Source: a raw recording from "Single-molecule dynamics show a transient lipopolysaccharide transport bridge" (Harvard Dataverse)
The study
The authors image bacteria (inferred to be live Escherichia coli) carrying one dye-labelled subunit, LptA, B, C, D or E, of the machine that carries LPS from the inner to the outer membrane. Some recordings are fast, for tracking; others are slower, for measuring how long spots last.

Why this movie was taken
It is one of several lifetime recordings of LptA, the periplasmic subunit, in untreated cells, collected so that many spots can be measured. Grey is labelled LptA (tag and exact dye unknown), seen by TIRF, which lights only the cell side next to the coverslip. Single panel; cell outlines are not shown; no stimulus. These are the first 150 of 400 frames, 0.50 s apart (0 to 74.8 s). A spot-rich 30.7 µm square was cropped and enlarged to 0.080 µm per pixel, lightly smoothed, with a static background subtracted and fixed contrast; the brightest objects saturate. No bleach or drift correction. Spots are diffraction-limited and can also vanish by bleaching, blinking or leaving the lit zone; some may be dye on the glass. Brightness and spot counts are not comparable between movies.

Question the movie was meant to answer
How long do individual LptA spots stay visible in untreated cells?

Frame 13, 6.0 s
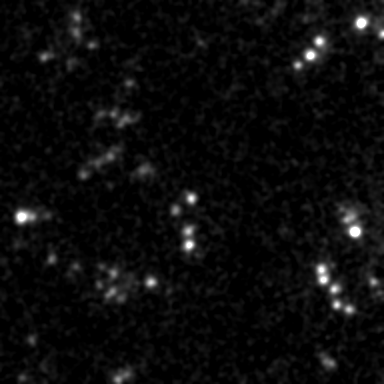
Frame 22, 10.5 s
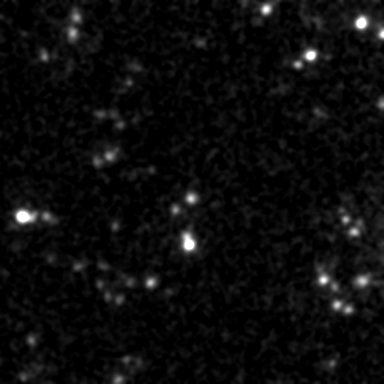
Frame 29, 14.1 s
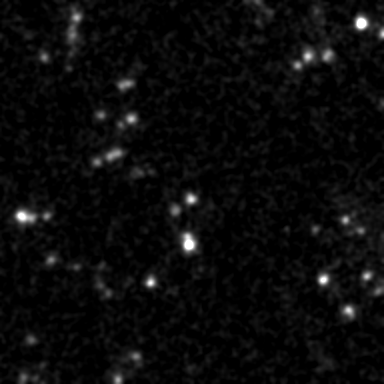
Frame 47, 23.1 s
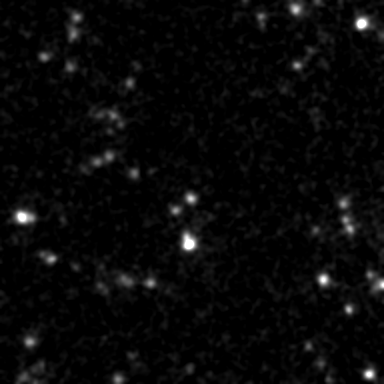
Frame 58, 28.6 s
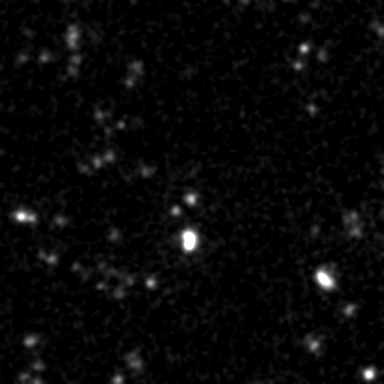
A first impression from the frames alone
A flanking LptA position is refilled about 47 s later at the same distance and direction from the lasting site. Frames: LptA is held about 0.8 µm from the lasting site at 4.0-8.5 s and is lost by 10.0 s. At 57.2-57.7 s LptA is resolved again about 0.8 µm away in nearly the same direction, by eye within about 0.15 µm. A fainter visit at 34.1 s is about 0.2-0.3 µm off. The notes record the first and last separately and do not connect them. Inference: the lasting site gives a local reference, so stage drift cannot fake the match. A docking place that outlasts its LptA would fit; so would chance within a narrow rod, or a long-lived dark state of the same dye.

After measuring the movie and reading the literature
Apparent return to an LptA spot: unproven coincidence
A labelled transport protein sat beside a lasting spot for about six seconds, and some 47 seconds later one dimmer, wandering spot came within about 0.12 µm of that place; this single match is not good evidence of a refilled docking place, and clear repeat stops in four LptA movies were no commoner than chance.

Limits first. This is one place in one movie. Docking would need two-colour imaging, which cannot be run here. One check of my own went against the simplest chance argument.

LptA is the periplasmic link of the machine that carries LPS to the outer membrane. A place where one LptA pauses, leaves and is replaced could mean a partner complex that outlives its LptA. The first reader proposed one beside a lasting spot.

The first visit is sound: a bright spot holds 0.855 µm from the lasting site for frames 9-20 (4.0-9.5 s), scattering by about 0.4 pixel. Of two later visits, one comes within 0.15 µm. The middle one (33.6-34.1 s) is about 0.17 µm off.

The proposed refill is real light, but not a held molecule. It appears at frame 110, overlaps the core, goes out to about 0.7-0.8 µm in frames 115-119, and is close to the core by frames 120-122. Out there it has under half the first visit's brightness. Its mean place differs by 0.12 µm, 0.09-0.16 µm depending on method. So the number in the claim holds; the constancy implied does not.

Is the match surprising? With the visits in the map of accessible area, chance is 0.14-0.35 per position. With them removed it falls to 0-0.12. So geometry alone does not settle it, and outlines are not shown.

The population test is cleaner but narrower. Four LptA movies gave 37 returns from 386 clear dwells within 0.16 µm, against 45.6 expected from nearby random positions; LptB gave 3/71 (4.0 expected) and LptC 12/147 (20.4). The main movie alone leans the other way: 18/126 against 14.9 (p=0.21), and 29/126 against 20.8 within 0.24 µm (p=0.016, uncorrected over 18 tests). The null often exceeds the data, so it may be generous. The test recovered 20 of 25 bright injected returns, but only 7 of 40 faint, blurred visits like the claimed one could be detected. It speaks to clear dwells only.

Could processing have made it? Smoothing and saturation blur merged positions, and TIRF projection of a curved cell could compress positions near an edge; the latter is untested. Block drift is about half a pixel or less, so drift did not.

I favour a mobile LptA passing near an earlier stop (about 70%). Refilling keeps about 10%; edge geometry and a dark-state return share most of the rest. The source text was unavailable. The nearest paper I opened says docking points do not seem limited. Nothing new is shown; interest is low.

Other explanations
1. A docking place that outlasts its LptA and is refilled: about 0.10. For: about 0.12 µm agreement; the low match probability with visits left out (0-0.12); the main-movie excess at 3 px. Against: the later spot is mobile, dim and probably offset beyond error; no pooled excess of clear returns in four LptA movies. Needs two-colour imaging, which cannot be run here.

2. Cell edge or pole geometry favouring this apparent place without binding: about 0.12. For: the visits lie at the outer end of the strip. Against: outlines are absent, and without the visits there is little independent evidence that the strip reaches there.

3. The same dye returning from a dark state: about 0.05. For: one colour cannot exclude it. Against: under half the brightness, and the light overlaps the core before going out. Not tested directly.

4. Drift, repeated frames or fitting error creating the match: about 0.03. Block drift is about 0.5 px or less and injected spots show bias under 0.1 px. Fitting choice moves the mismatch between about 0.09 and 0.16 µm.

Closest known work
Nearest opened: PMC11898776 (passages read). Bulk LPS export in E. coli followed with labelled wheat germ agglutinin; it says LptD is present all around the cell and that docking points do not appear limited. Same machine; it does not measure LptA returning to a place. What would be left as new is a refilled LptA place, which is not shown here.

PMC5147803 (passages read): confined diffusion of FepA and TonB in E. coli membranes, treating cell curvature and exposure effects. Same geometry problem, other proteins, no return test in the passages read.

PMC13742822 (opened): LptB2FGC-LptH structures; short entry, no match for the single-molecule terms.

Not opened: PMC10842706 (source) and PMC5858563, both unavailable; PMC3144238, photoblinking in localisation counting (listing only). Other Lpt hits were seen as listings only.

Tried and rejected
- Free-width two-spot fits and fits over a flank-free core template: the mismatch varies but stays within about 0.16 µm.
- Fixed-width multi-spot fits split unstably on merging and saturation; not used there.
- Template fits failed on frames 66-67 and 70 is faint, so that a check mean was discarded; frames 68-69 used singly.
- The threshold detector missed the flank in frames 115-119, so its '0 of 12 within 2 px' is not used as evidence.
- My 'small strip' chance estimate did not survive leaving the visits out; demoted.
- Sensitivity to faint blurred visits tested after review: 7/40, against 37/40 for bright steady ones.
- First population script crashed, repaired in a check, repeated with more draws and three radii in a check.

